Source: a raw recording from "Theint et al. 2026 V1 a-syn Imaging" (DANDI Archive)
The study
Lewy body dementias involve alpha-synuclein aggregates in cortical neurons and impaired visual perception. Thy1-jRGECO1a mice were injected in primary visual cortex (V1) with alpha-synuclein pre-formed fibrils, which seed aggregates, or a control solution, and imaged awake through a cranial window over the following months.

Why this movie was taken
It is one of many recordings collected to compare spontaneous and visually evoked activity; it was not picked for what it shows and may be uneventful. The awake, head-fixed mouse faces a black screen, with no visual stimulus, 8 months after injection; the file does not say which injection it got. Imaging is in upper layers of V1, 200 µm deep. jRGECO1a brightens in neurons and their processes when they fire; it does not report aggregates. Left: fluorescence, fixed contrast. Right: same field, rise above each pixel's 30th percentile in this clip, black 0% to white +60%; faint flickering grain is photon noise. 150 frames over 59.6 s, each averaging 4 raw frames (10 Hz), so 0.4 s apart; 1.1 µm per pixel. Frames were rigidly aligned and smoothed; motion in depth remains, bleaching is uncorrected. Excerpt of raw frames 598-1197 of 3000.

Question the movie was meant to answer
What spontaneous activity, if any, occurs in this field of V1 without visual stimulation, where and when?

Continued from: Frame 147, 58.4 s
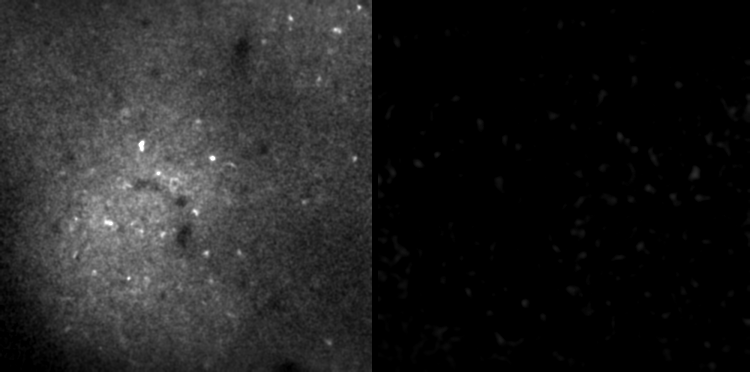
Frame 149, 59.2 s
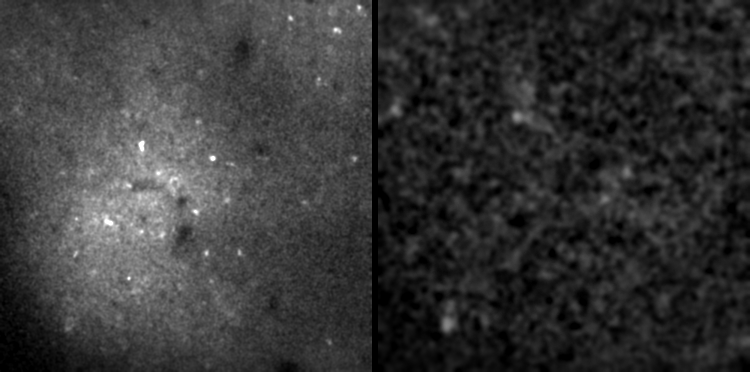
The network's lull ends as shared activity returns: the neuropil brightens faintly in the upper and right field at 58.8 s and then across the whole field by 59.2 s, from about 7% below to 5% above its usual level. Details of the vessel outline and a few puncta change at 59.2 s, but puncta contrast overall does not, so synaptic and axonal calcium probably accounts for most of the brightening.

Above the vessel, a weak soma-sized site at 58.8 s gives way to a compact spot about 30 µm away with a short tail reaching back toward it. The spot was also weakly raised at 55.6 s. This could be a neuron and its proximal dendrite filling with calcium, but structures shifting through focus fit as well. The recurring lower-left site, last raised at 57.2 s, rises by about 30% over a soft fluorescent patch, so a neuron spiking on and off there is the better-supported event. Of two small sites right of the vessel, one matches a newly visible punctum, so refocusing is likely. All remain weaker than the early ensemble.

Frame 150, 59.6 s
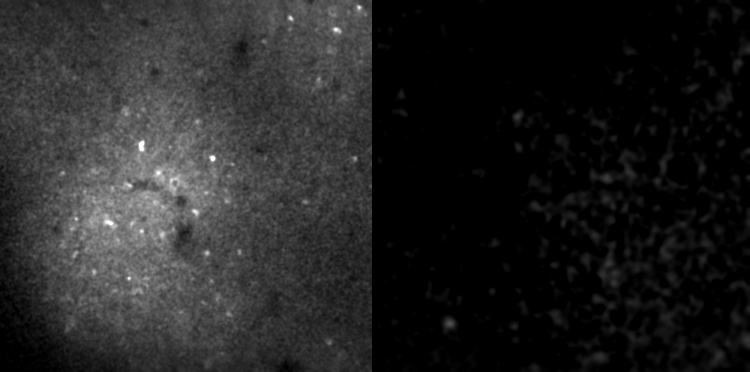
The network's last brightening does not develop into an ensemble event: the neuropil falls within 0.4 s to about 5% below its usual level, most in the upper left and least toward the lower right, where a faint, grainy remnant survives. The vessel segment and the ring-shaped soma look slightly different, but puncta contrast is unchanged, so this is probably another short pulse of shared synaptic activity ending rather than the tissue leaving focus. The indicator in these mice is fast enough to follow such a fall.

Two sites outlast the pulse. The compact spot above the vessel keeps about two thirds of its local rise while its tail vanishes, so calcium clearing from a briefly active soma is possible, but the tail is no longer good evidence for a dendrite. The lower-left site stays raised over its soft fluorescent patch, supporting a neuron that is still firing there. The two sites right of the vessel no longer stand out, as brief refocusing or weak transients would predict.

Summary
Layer 2/3 neurons in awake V1 fire on recurrent, thalamic and arousal-related input even without a visual stimulus. Calcium enters with spikes and brightens jRGECO1a, which dims quickly as calcium is cleared. Here single cells fired sparsely, while the neuropil pulsed as a whole.

Four neurons spread over about 170 µm brightened together at 0.4–1.2 s. The leader, a ring-shaped lower-field soma, fired again at 2.4–2.8 s with a different partner about 60 µm away, and without the other three at 26.4 and 43.6–44.0 s. From 46.4 s the same four cells became active again; all were raised at 48.4–48.8 s, and the leader fell silent by 51.2 s. Other neurons fired briefly and some repeatedly: one near the upper margin at 17.6, 19.2 and 22.0 s, one beside the small ring-shaped soma at 25.6 and 32.4 s, and one in the upper left at 46.0, 50.8 and 56.0 s.

The neuropil brightened and dimmed across the whole field many times, from about 14% below to 11% above its usual level. It was bright at 3.2, 8.4, 17.6 and 46.4–48.4 s and dim at 2.0, 28.0, 33.6 and 54.0 s. Bright puncta did not brighten or dim with it and stayed sharp at the extremes, so shared synaptic and axonal activity is the likeliest cause.

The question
The movie answers this largely. Spontaneous activity occurs in two forms: sparse, brief firing of scattered neurons, including one four-cell group that recurs about 46 s later, and field-wide neuropil pulses lasting from one frame to a few seconds. The best cellular evidence is at 0.4–1.2, 2.4–3.6, 26.4, 43.6–50.0 and 50.8 s. The sites at 7.2, 34.4, 36.0 and 39.2 s are weaker, and small spots on puncta, as at 29.6 s, may be refocusing.

Slight focus changes occur, notably at 8.8–9.6 and 48.4–49.6 s, and may alter some spots. The 0.4 s sampling cannot order near-simultaneous onsets, and no travelling wave was seen. One minute with unknown injection says nothing about an effect of alpha-synuclein.

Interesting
1. The same four neurons are active at 0.4–1.2 s and 46.4–49.2 s, with different time courses in each. This could be a functionally connected ensemble of the kind known from mouse visual cortex [PMC8376248], or common arousal drive. That the places match is fairly sure; that they are connected is not. Longer recordings, running and pupil records, and stimulating the leader alone would test it.

2. The neuropil rises and falls in proportion to its resting indicator while the puncta do not, which light absorption, laser drift or defocus would not produce. Confidence that it is calcium is fairly high. In V1, neuropil signals are coherent over at least 200 µm [PMC5519560]. Local field potential and pupil recordings could show what drives the pulses.

3. Many compact puncta stay bright all minute without following the neuropil. Lysosomal jRGECO1a is likely, since such puncta contain LAMP-1 and do not respond to spikes in other mice [PMC4846379]; lipofuscin remains possible. LAMP-1 and phospho-synuclein staining of this tissue would check their identity and any link to aggregates.

